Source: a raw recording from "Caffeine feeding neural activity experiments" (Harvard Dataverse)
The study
Five starved, tethered adult female Drosophila were imaged in 4-min trials before, during and after drinking sucrose alone (one fly) or sucrose with 8 (one fly) or 40 mg/ml caffeine (three flies), to follow neural activity and behaviour around feeding. Controls are pre-feeding trials and the sucrose-only fly; trials of one fly are repeated measures.

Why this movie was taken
It is one whole post-feeding trial of high-caffeine fly 2, starting 36.9 min after the start of its feeding trial (40 mg/ml caffeine + 8 mg/ml sucrose). All neurons express GCaMP6f and tdTomato. Top left: two-photon cross-section of the cervical connective (axons between brain and nerve cord), dorsal up (inferred), GCaMP6f green (calcium), tdTomato magenta (anatomy), not motion-corrected. Top right: motion-corrected GCaMP dF/F, black 0 or less, blue 40%, red 100%, orange 200%, yellow 300%, white 400% or more; F0 is this trial's own dim frames, so absolute baseline is not compared; residual motion can mimic signal, mainly at edges. Bottom: synchronised side camera, fly on air-supported ball, head right. 243 frames, 0.986 s each (0-239.5 s), averaging 16 scans; moving legs or ball blur. 0.48 µm/px across, about 0.5 vertically (inferred); side-view scale unknown.

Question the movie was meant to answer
Does calcium activity in the connective change during this trial, where and when, and how does it relate to the fly's visible behaviour?

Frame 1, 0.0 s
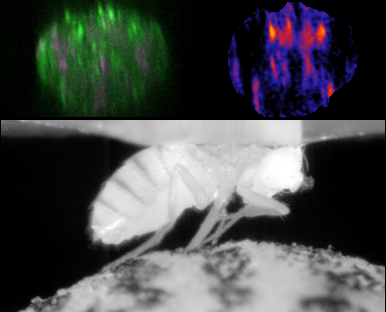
The cervical connective is the fly's neck cable, where descending axons carry brain commands to the leg, wing and abdominal circuits and ascending axons report body state and ongoing action back to the brain. Each patch in the cross-section is an axon or bundle cut across. Spikes open calcium channels, so GCaMP6f reports recent firing, while tdTomato marks anatomy. Because each frame pools about a second, single spikes are lost and only sustained or population activity shows.

This fly drank concentrated caffeine about 37 minutes ago. In other work, caffeine blocks adenosine receptors, inhibits phosphodiesterases and opens ryanodine receptors on internal calcium stores; in flies its wake-promoting effect does not need the one known adenosine receptor and works through dopamine (PMC4751479). The trial probes whether axon traffic is altered and still tied to behaviour.

Activity is already patterned. Paired dorsal tracts on either side of the midline are raised about 80–220% above this trial's dim frames, with weaker paired ventrolateral bundles, while much of the lateral and central ventral connective sits near baseline. That near-symmetry suggests coordinated left-right firing rather than motion, though the ventrolateral spots lie at the edge and are less certain. The fly stands with sharply resolved legs on the ball, and a bristled tip, probably the labellum, protrudes slightly at the front of the head, so these axons are active without obvious walking. One frame cannot say whether this is tonic or a passing event.

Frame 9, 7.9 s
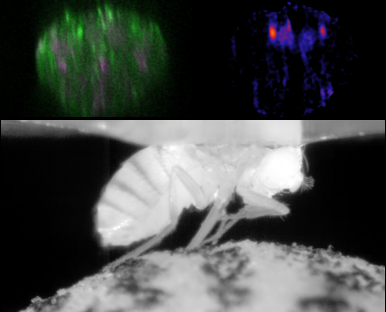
The connective is quietening, and the decline begins during a brief leg adjustment. At 1–2 s a second hind leg slides into view beneath the abdomen and the thin front struts shift; within a few seconds the legs settle and then hold still. Over the same seconds the lateral dorsal bundles dip at 1 s, rebound to their starting level at 2 s and dip again at 3 s, so part of this flicker could be leg feedback, though slight tissue movement could also produce it. A steadier fall follows. The medial dorsal tracts sink from roughly 80% to 30–50%, the ventrolateral bundles shrink to faint remnants, and the columns below the dorsal tracts nearly reach baseline. GCaMP6f usually decays within about a second or so, so this probably reflects firing that tapers off rather than slow dye kinetics.

The two lateral dorsal bundles hold out longest, one still peaking near 170% and its partner at about half that, so the earlier symmetry is weakening and these axons may carry a more tonic signal.

The abdomen twitches forward with the legs at 2 s, returns, and draws down and forward again only near 8 s, after most of the decline. Abdominal motor commands or stretch feedback could contribute, but the timing does not establish that, nor implicate caffeine.

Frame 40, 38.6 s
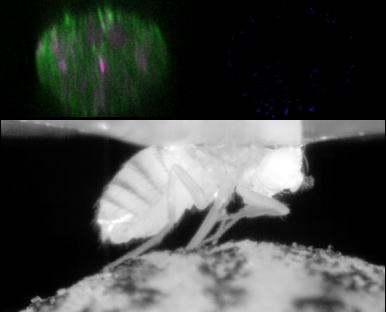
The connective passes through a brief burst in a different set of axons, then falls to its lowest activity so far. The earlier dorsal axons have mostly faded by about 13 s. At 15.8 s two small superficial dorsolateral foci, one on each side, and a dorsal midline bundle switch on within one frame, peaking at 16.8 s near 100% with spots close to 200%. Matching bright spots in the raw GCaMP6f make edge motion an unlikely sole cause. They have dimmed by about 21 s, and almost nothing rises above this trial's minimum afterwards. This handover suggests separate axon groups firing in turn, rather than one global rise.

The two large round medial profiles stay visible with tdTomato but are now dark in GCaMP6f. The medial "tracts" noted earlier are therefore probably two large axons, perhaps giant fibres, whose calcium dropped.

The abdomen is drawn forward at about 14 s, with the labellum pulled in slightly, and is already being released when the burst starts, so these axons did not trigger that movement. Feedback from the release, or an unrelated command, is possible. Later small abdominal shifts and slow rocking of the ball under planted feet occur with no visible calcium signal. Near-zero dF/F means close to this trial's minimum, not silence.

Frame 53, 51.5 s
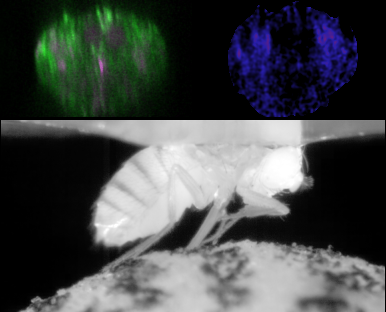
The connective switches abruptly from near-minimum activity to a broad, bilateral rise in its flank axons, after the fly has shifted its posture. The ball rolls slightly backward under the feet until about 42 s and rebounds at 43.5 s, just as the abdomen is drawn forward and the labellum pulled in. Weak signal around the central and ventral midline appears with this movement, from about 42 to 49 s, too faint and patchy to call more than low-level firing. Then, between 49.5 and 51.5 s, lateral and dorsolateral axons on both sides reach mostly about 40%, with foci near 100%. Raw GCaMP6f brightens there too with almost no tdTomato change, while the two large round profiles and much of the midline stay dark. That selectivity argues against a uniform gain or focus change, though a slight tissue shift may add to the edge signal.

Many axons are therefore probably recruited together. The fly does not walk, but the abdomen has extended again and the ball has rolled gently forward over the preceding seconds, so feedback from this postural adjustment is possible; a shift in arousal or motor preparation would look the same. Whether this is a brief burst or a lasting state is not yet clear.

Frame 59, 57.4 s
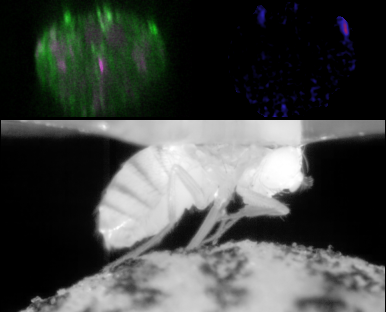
The broad flank recruitment proves transient, and firing narrows to two small dorsal axons or bundles, one on each side. The flank signal weakens unevenly from 52.5 s and is nearly gone by 57.4 s, so it was a burst of a few seconds rather than a lasting state. At 54.4 s, as it fades, the two superficial foci switch on within one frame and peak around 100% at 55.4 s, with matching bright spots in raw GCaMP6f, so they are unlikely to be edge motion alone. They are probably a left-right pair, although one dims by 56.4 s while its partner holds on longer. They lie at the same two places as the dorsolateral foci that fired at 16–18 s, this time with little from the dorsal midline bundle.

The abdomen bends slightly downward and forward around 56–57 s, after the pair comes on, and the ball begins to roll back a little under planted feet. That order would suit a descending abdominal command, but at 16 s the pair came on while the abdomen was being released, and preparatory muscle tension could also be sensed. One small movement cannot decide.

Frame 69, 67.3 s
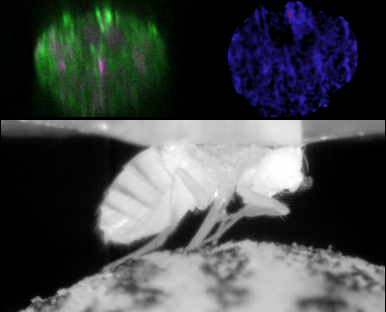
The small dorsal pair fires again, now with other axons, before activity spreads thinly through the connective. Both foci are off by 59.4 s, reappear faintly together at 61.4 s and peak near 100% at 64.3 s. A dorsal midline bundle then joins at roughly 100–200%, with a weaker ventrolateral spot and faint central and ventral signal. The same trio fired at 16–18 s, which strengthens the case for a left-right pair. By 67.3 s the pair has mostly faded and most of the cross-section sits at a low, patchy rise, mostly under 50%. The two large round profiles stay dark, so a uniform gain change is unlikely, though a slight focus shift could contribute to so weak a rise.

The abdomen draws forward around 63–65 s, after the pair returns, relaxes a little and is drawn forward again at 67.3 s. At the first draw the labellum pulls in slightly and the ball rolls forward under the planted feet, so this looks like a whole-body postural adjustment. The pair has now preceded an abdominal draw twice but followed one at 16 s, so a fixed abdominal command is doubtful; the later broad signal could include sensory feedback. Three episodes remain only an association.

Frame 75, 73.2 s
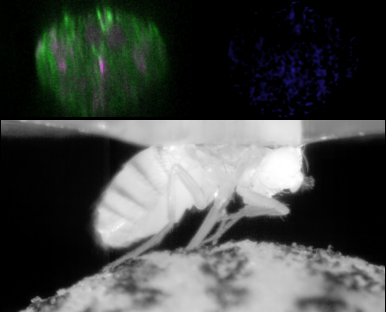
The connective drops back toward its minimum. The thin, widespread rise and the faint dorsal midline spot persist through 68.3 s, then fall sharply by 69.3 s. What remains flickers weakly, mostly in central and ventral axons, and by 73.2 s the flanks are nearly at baseline. The small dorsal pair does not switch on again, and the two large round profiles stay dark.

The abdomen extends slightly backward around 68 s, as the broad signal is ending, then settles a little lower while the legs and ball hold still. The earlier forward draw is therefore being released, perhaps by relaxing abdominal muscles, without the dorsal pair firing again. The broad rise lasted only a few seconds around this movement, which fits sensory feedback or brief arousal. Its low, diffuse texture also leaves a small movement-linked focus shift possible. Once settled, the posture evidently needs no strong rise above this trial's baseline to be held.

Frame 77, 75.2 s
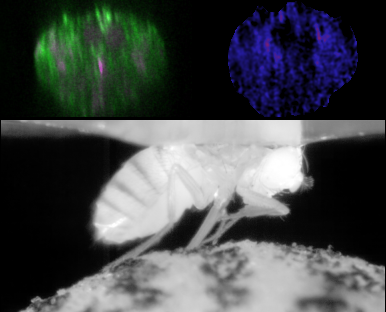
Axons on both flanks of the connective are recruited again, ending the quiet spell within about a second. At 74.2 s the weak central and ventral signal has given way to faint signal in the flanks. By 75.2 s most flank axons are raised, many around 30–50%, with foci near 100% in matching columns just lateral to the two large round profiles. Those profiles and much of the midline between the columns stay dark, and the small dorsal pair does not stand out.

This resembles the burst near 51 s, so a recurring shift in arousal or motor state is plausible. Raw GCaMP6f brightens modestly without an obvious parallel tdTomato rise, favouring calcium, although the tissue shifts slightly and could add to the edges.

The abdomen lifts a little by 74.2 s, before the strong rise, and the ball rocks slightly forward under the planted feet at the same moment, as it did before the 51 s burst. Sensory feedback from abdomen or legs therefore fits this order, but a shared command is also possible. Abdominal movement evidently does not always require strong firing of the dorsal pair first.

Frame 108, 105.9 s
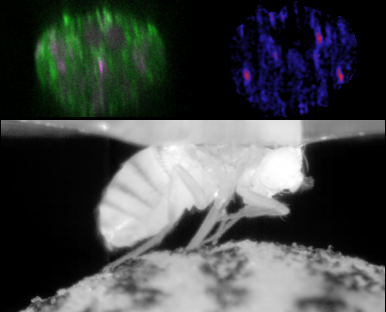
The connective now moves repeatedly between activity patterns as the abdomen flexes and extends. Flank axons are raised at 85.1 and 100.9–102.9 s, both times with the abdomen extended, as around 51 and 75 s. Dorsolateral foci reach about 150–200%, more strongly on one side. When the abdomen is drawn forward, at 80.2 and 96.0 s, weaker central, ventral and edge signal replaces much of this and the columns beside the round profiles drop close to baseline. The flank axons may therefore carry extension commands or stretch feedback, and the central ones flexion-related traffic. At 91.0 s the abdomen is extended but the flanks are quiet, so posture alone does not set the signal. Movement-linked focus shifts could still contribute.

The small superficial dorsal pair fires twice more, at 81–83 s just after a flexion and at 102–104 s with the abdomen held extended. It now has no consistent order relative to abdominal movement, which weakens its reading as an abdominal command.

A ventrolateral pair strengthens between 82 and 88 s and stays raised in both postures, perhaps related to standing or arousal. The labellum draws in slightly with each flexion, and the ball rocks under planted feet, most clearly forward after the 96 s flexion. The fly does not walk.

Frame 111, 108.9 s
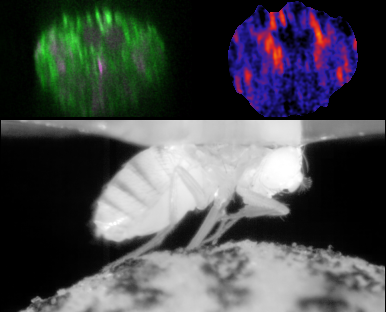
The columns just lateral to the two large round profiles fire together again as the abdomen extends, after falling almost silent during a flexion. The abdomen is drawn furthest forward at 106.9 s, with the labellum pulled in; the columns are then near their minimum, while a compact midline spot and weaker central and ventral signal rise briefly. The abdomen starts to unbend in the next second, blurring at 107.9 s, while the columns rise only slightly. By 108.9 s they have jumped, with foci at roughly 150–200% on both sides, as the abdomen extends further. GCaMP6f rises within a fraction of a second, so a strong command that started the movement might have shown earlier. The order mildly favours feedback from stretch or movement, or a report of ongoing action, over a trigger for extension, but the lead is a single frame. Raw GCaMP6f brightens in the same columns and the round profiles stay dark, making focus shift alone unlikely.

The ventrolateral pair stays raised throughout, and a weaker neighbour joins on one side from 106.9 s. These axons fire steadily across the posture change, apparently separate from the column burst. The feet stay planted and the ball rocks slightly forward as the abdomen extends.

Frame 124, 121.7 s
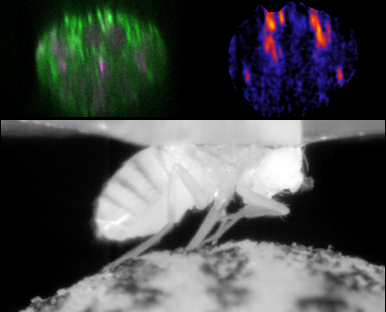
The columns just lateral to the two large round profiles keep firing for about 13 s, so the burst at 108.9 s opened a sustained episode. They strengthen on both sides to roughly 200–300% by 114.8–117.8 s while the abdomen stays extended, then fall to about 100–200% by 121.7 s as it draws in very slightly. GCaMP6f would decay within seconds without new spikes, so the axons must keep firing. That weakens a purely movement-triggered signal and fits stretch feedback, a holding command or arousal; the peak without an obvious further extension argues against a simple readout of abdominal angle.

The other flank axons follow a less steady course: their low, diffuse signal dips at 112.8 s, returns by 114.8 s and nearly vanishes by 121.7 s, leaving the columns more isolated. Such selective persistence makes a general focus change an unlikely explanation for the columns. The ventrolateral pair remains near 100%, shrinking slightly at the end, while legs and ball hold still.

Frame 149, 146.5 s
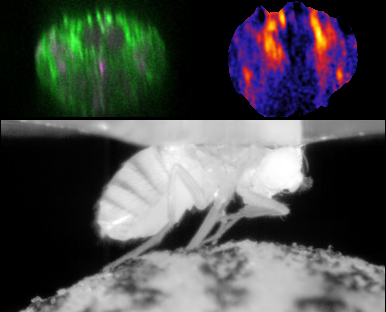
The columns just lateral to the two round profiles keep firing in every frame, but their strength follows the abdomen, and a renewed burst across the flanks joins at the end. They drop to roughly half, about 75%, at 123.7–124.7 s as the abdomen is drawn sharply forward and the labellum pulls in, while central, ventral and lateral edge axons rise briefly. They recover by about 128 s. The superficial dorsal pair fires again just after this flexion, at 125–127 s, near 100% on both sides. The columns weaken once more at 134–139 s, when the abdomen sits slightly lower and a faint central midline signal appears. Even then they hold around 70–100%, and the ventrolateral pair stays active, so both sets seem to carry sustained traffic, perhaps postural tone or arousal, that movement modulates.

The abdomen then extends and the ball rolls forward under the feet between 140 and 143 s. The columns climb from 144 s and surge by 146.5 s to about 200–300%, with many flank axons raised and the midline dark. Raw GCaMP6f brightens in the columns too. Extension again precedes the burst, favouring feedback or a state report over a trigger, although the peak comes as the abdomen is already drawing in slightly and the ball rolls back. The fly does not walk.

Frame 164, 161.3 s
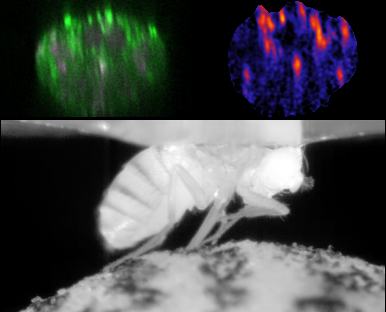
The connective lets its broad flank burst lapse as the abdomen flexes, then recruits a sparse new set of axons around a second flexion. The flank signal is already weaker at 148.5 s and mostly gone by 151.4 s. The columns beside the two round profiles fall with the abdomen: as it is drawn strongly forward between 151.4 and 153.4 s, and the labellum pulls in, they sink from about 200% to roughly 80%, while lateral edge, central and ventral axons rise briefly. At 154.4 s the abdomen springs back and the ball rolls forward under the feet, and within about a second the columns recover to about 140–200%. Their strength therefore varies with movement here, as at 96, 107 and 124 s, which suits extension-related feedback or command better than a purely internal drive.

The dorsal pair then switches on at 160.3 s, near 100% on both sides with the dorsal midline bundle, before the abdomen is drawn forward at 161.3 s. The tdTomato-rich midline profile rises above 100% only as the abdomen moves. The midline signal is thus linked in time to flexion, although command and feedback both remain possible. The columns and ventrolateral pair stay active, and the fly does not walk.

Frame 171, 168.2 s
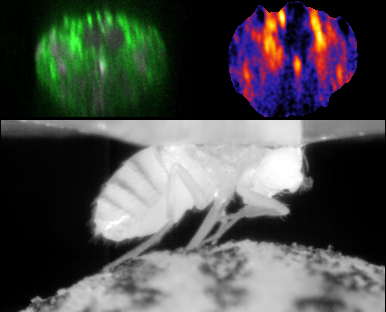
The connective passes from a flexion-linked midline burst back to strong flank firing, this time with both active together. The midline axons peak at about 300% or more at 162.3–163.3 s, with a weaker ventral extension, while the abdomen rocks back briefly and is drawn forward again. They then decline but hold near 200% at 168.2 s with the abdomen lifted, so they are not a simple flexion readout. The superficial dorsal foci fade by about 164 s, outlasted by the midline.

The columns beside the two round profiles strengthen by 164.3 s, in the same frame in which the abdomen starts to move back, and reach about 200–300% as it extends and lifts between 166.3 and 168.2 s. The onset is therefore not resolved here: feedback, a shared command and a state signal all fit. The wider flanks step up with the columns at 164 s and rise more clearly near the end, as the abdomen extends furthest, which suits movement or stretch feedback. The round profiles stay dark and the ventrolateral pair stays active, while the feet stay planted and the ball only rocks slightly.

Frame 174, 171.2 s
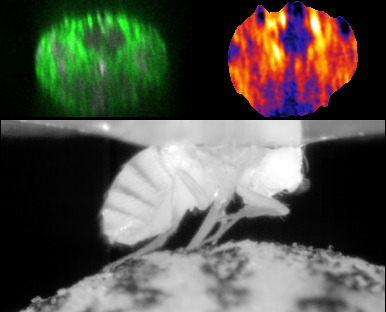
The connective escalates into its broadest burst so far, recruiting nearly all flank axons as the abdomen starts to flex again. Flank signal spreads outward and ventrally from 169.2 s and reaches about 100–200% over most of both sides by 171.2 s, with peaks of 300–400% in the columns beside the round profiles. Raw GCaMP6f brightens broadly with only a slight tdTomato rise, favouring calcium. The round profiles rise only faintly, possibly from neighbouring glow, so a uniform gain change remains unlikely.

The abdomen draws forward and down, slightly by 169.2 s and more clearly by 170.2–171.2 s, while the midline axons fall from about 200% to 100–150%. In the flexions at 80–153 s the columns dropped as the abdomen was drawn in; now they keep climbing, and the midline falls. Flank axons are therefore not specific to extension, nor midline axons to flexion. Shared arousal, general abdominal effort or movement feedback now fits the flanks better. At 171.2 s the near-side hind leg shifts slightly, the ball rolls forward under the feet and the labellum starts to pull in, so leg and mouthpart feedback may add to the signal, but the fly does not walk.

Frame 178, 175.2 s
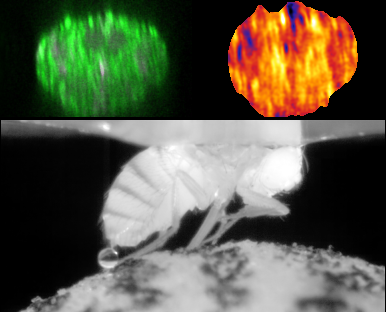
The fly excretes, and the connective's activity spreads to almost its whole width. A clear fluid droplet is first blurred at the abdomen tip at 172.2 s, sharp by 173.2 s, and still hangs there. It is probably hindgut fluid. The flexion and escalating flank burst just before it now look more like preparation for expulsion than a generic shift in arousal, although one event cannot assign the axons to that task.

The flanks are already strong before the droplet shows. Ventral axons and the midline fill in afterward, mostly at 174.2–175.2 s, when the abdomen draws up from the hind leg, and the superficial dorsal pair joins at about 130%. That late recruitment fits sensory feedback from the hindgut or abdomen, or a wider arousal. The round profiles also rise to about 100% in dF/F but remain dim in raw GCaMP6f, so neighbouring glow or a small focus shift may contribute.

The labellum, out since the trial began, pulls in from 171.2 s and is hidden by 174.2 s. Smaller pulls accompanied the earlier abdominal draws, so this looks like a stronger version of the same coordinated contraction. The ball stays still after 172 s, so walking is not the driver.

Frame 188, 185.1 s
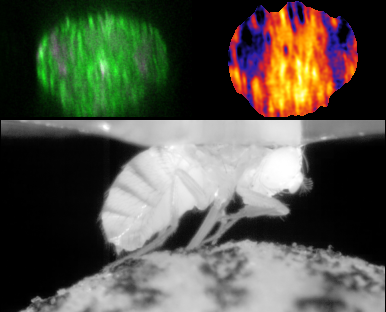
Calcium rises through the core of the connective as its dorsolateral flanks shut down, so this is a redistribution rather than continued general excitation. One flank fades by 178 s, the other clearly by 182–185 s, and the superficial dorsal pair is brief again, peaking near 176 s and fading by 180 s. Central and ventral axons climb to 300–400% or more around 180–183 s and ease only slightly by 185.1 s. The two large round profiles, dark in raw GCaMP6f at 175.2 s, are now nearly as bright as their neighbours and peak last, near 200% at about 185 s. They keep rising while the columns beside them fade, so glow no longer explains them and genuine calcium entry is more likely, though a focus shift remains possible.

The droplet is gone by 176.2 s. The labellum reappears at 178.1 s and is back at its usual position by about 181–183 s, before pulling in slightly at 185 s. The core was active before this, so mouthpart extension did not start the event, though feedback may help sustain it. With legs and ball still, such slow, widespread calcium could reflect prolonged firing or, speculatively, caffeine-driven release from internal stores.

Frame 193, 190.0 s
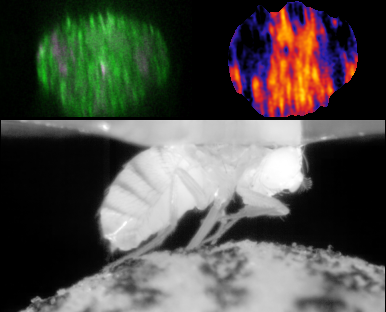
The core of the connective is slowly clearing its calcium while the dorsolateral flanks sink to this trial's minimum. Central and ventral axons ease from peaks of 300–400% to mostly about 150–250%, and the tdTomato-rich midline profile loses much of its GCaMP6f signal. The two large round profiles remain near 200%, more slowly fading than many of their ventral neighbours.

The decline is smooth and shared by many axons over 5 s, far slower than GCaMP6f decay alone. That fits either firing that tapers together or slow pumping of a large calcium load out of the axons; the movie cannot separate them, or show a caffeine effect on stores. The ventrolateral pair that fired through the middle of the trial has nearly shut off, at about 20%, while a second pair, more ventral and closer to the midline, stays near 150%. That second pair sits where ventrolateral bundles were active when the trial opened, so the set of active axons has changed.

The labellum stays out, slightly drawn in by 190 s, and the abdomen tip shifts only a little. Because the core falls while the proboscis is still extended, mouthpart feedback alone is a weaker explanation for the event. Legs and ball hold still.

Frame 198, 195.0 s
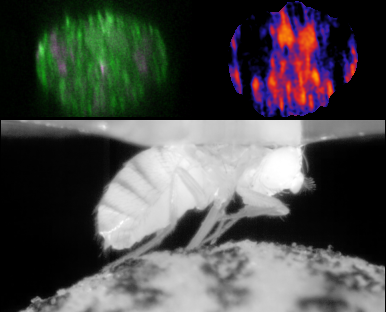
The core of the connective keeps clearing its calcium, but unevenly: the two large round profiles lag behind and now stand out. Most central and ventral axons fall from about 150–250% to a patchy 50–150% by 195 s, with a few ventral foci near 200%, while the round profiles ease only slightly, to about 150–170%. They were also late to brighten. Slow entry and slow clearance would suit thick axons, perhaps giant fibres, whose membrane is small relative to their volume, so pumps take longer to empty them. Lingering low-rate firing could look the same. This smooth, axon-specific decay makes a focus shift a weaker explanation for their rise.

The abdomen gradually lifts and extends, and the ball rolls slowly forward under planted feet, a return toward the posture held before excretion. Yet the dorsolateral flanks stay near this trial's minimum and the once persistent columns fade to about 30–45%, so extension alone does not recruit them. The labellum moves slightly in and out and ends further out as core calcium falls, again separating mouthpart extension from that signal. The legs do not step.

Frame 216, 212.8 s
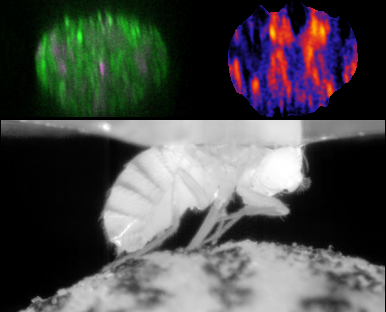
The core of the connective finishes its slow calcium decline, then paired columns of axons beside the two large round profiles switch back on. By about 201 s most central and ventral axons sit near or below 50%, roughly 20 s after their peak. The round profiles linger longest but stop falling, levelling off near 100% from about 205 s. That plateau favours continuing low-rate firing over slow clearance alone.

From about 204 s, foci along the profiles' outer sides strengthen, reaching about 200–250% dorsally by 212.8 s, with weaker columns extending ventrally on both sides. Matching spots brighten in raw GCaMP6f while the midline stays low, so this is renewed, selective firing rather than leftover calcium. The more ventral of the two ventrolateral pairs also climbs back above 100%, as do lateral edge bundles on one side, while the pair that was active through mid-trial stays almost off.

The abdomen draws downward and forward by 204 s and stays flexed as the columns build. They therefore do not simply report extension; a gradual return of postural drive or arousal is more plausible, though feedback from flexion could contribute. The labellum partly retracts between 198 and 204 s, together with this flexion and well after the core began to fall. Legs and ball hold still.

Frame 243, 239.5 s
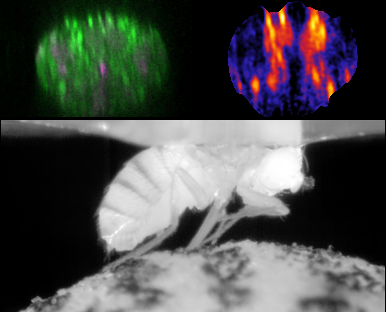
The paired columns beside the two large round profiles build further until about 222 s, then hold about 200–300% dorsally to the end of the trial. They stay strong while the abdomen is drawn down and after it lifts by 235.5–239.5 s, so they fit a sustained postural or arousal drive better than a readout of abdominal angle. In other work, descending neurons that encode resting lie medially, close to the giant fibres, and at the lateral extremities of the connective, and may set postural tone (PMC9605690). This late extension brings no broad flank burst; instead, lateral edge bundles shrink as it happens, and the midline falls toward the trial minimum. The more ventral ventrolateral pair strengthens to about 170–190%, and its mid-trial neighbours return only weakly.

The round profiles stay near 100%, so slow clearance alone now looks less likely than continuing low-rate firing, although glow from the columns could contribute. The labellum moves slightly outward as the abdomen lifts, without a matching burst. The ball is now almost motionless, unlike its slight rocking through the first 170 s.

Calcium therefore changes in distinct axon groups, some loosely tied to abdominal movement or excretion, without any walking. This single trial cannot show that caffeine caused the pattern.

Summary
The neck connective carries descending commands and ascending state reports, and GCaMP6f showed which axons were recently active. Dorsal tracts, including the two large round profiles, began raised and faded by about 13 s. A small superficial dorsal pair then fired in eight separate bursts of a few seconds (about 16, 55, 64, 82, 103, 126, 161 and 175 s). Both flanks burst briefly (51, 75, 85, 101 s). From about 109 s, columns beside the round profiles stayed active for over a minute, dipping when the abdomen was drawn forward.

From 169 s a wave built in the flanks. The fly expelled a droplet at 172–173 s, activity filled the connective by 175 s, the core peaked around 180–183 s and the round profiles near 185 s. The core then faded over about 20 s. The columns returned from about 204 s and lasted to the end. That final state resembles the opening one, with the round profiles and the same ventrolateral pair raised, so it is probably a recurring tonic state. The fly never walked; it flexed its abdomen, moved its labellum and rocked the ball slightly.

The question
Partly answered. Calcium clearly changes, both in selected axons (0, 121.7 and 239.5 s) and across nearly the whole connective (175.2 s), against a near-minimum state (38.6 s). Walking explains none of it, although a leg shifted at 1–2 s and the ball rocked under planted feet until about 200 s.

Between 80 and 155 s each clear abdominal flexion lowered the columns and briefly raised central, ventral and edge axons. That link failed later: the columns climbed through the flexion before excretion and again after 204 s. The dorsal pair had no consistent order relative to abdominal movement. The largest event builds before the droplet appears and outlasts it, so it accompanies excretion but is not simply caused by it. Command, feedback and arousal cannot be separated at one frame per second, and weak signals could include focus shifts. At its peak 88% of the cross-section exceeded 100%, against at most 9% in four comparison trials with walking flies, one of them a high-caffeine fly at 25 min. These were different flies and times, so caffeine is not shown to be the cause.

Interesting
1. The large event moved from flanks to core to round profiles (169–185 s). This could be spreading excitation or slow calcium release, perhaps caffeine-driven. The order is fairly certain, the mechanism is not. Test it with voltage imaging, ryanodine receptor knockdown and sucrose-fed controls.

2. The labellum pulled in as the abdomen was drawn forward, slightly in nearly every clear flexion from 14 to 153 s and completely at excretion (171–174 s). One motor program may couple the two, with excretion as its strongest form. The coupling is fairly certain in this trial, its cause is not. Score it in other flies, then silence hindgut sensory or proboscis motor neurons.

3. The columns fired for tens of seconds in a standing fly. Descending neurons that encode resting lie beside the giant fibres and may set postural tone (PMC9605690), which fits, but the identity is a guess. Identify the axons with split-GAL4 lines, then silence them while measuring posture.

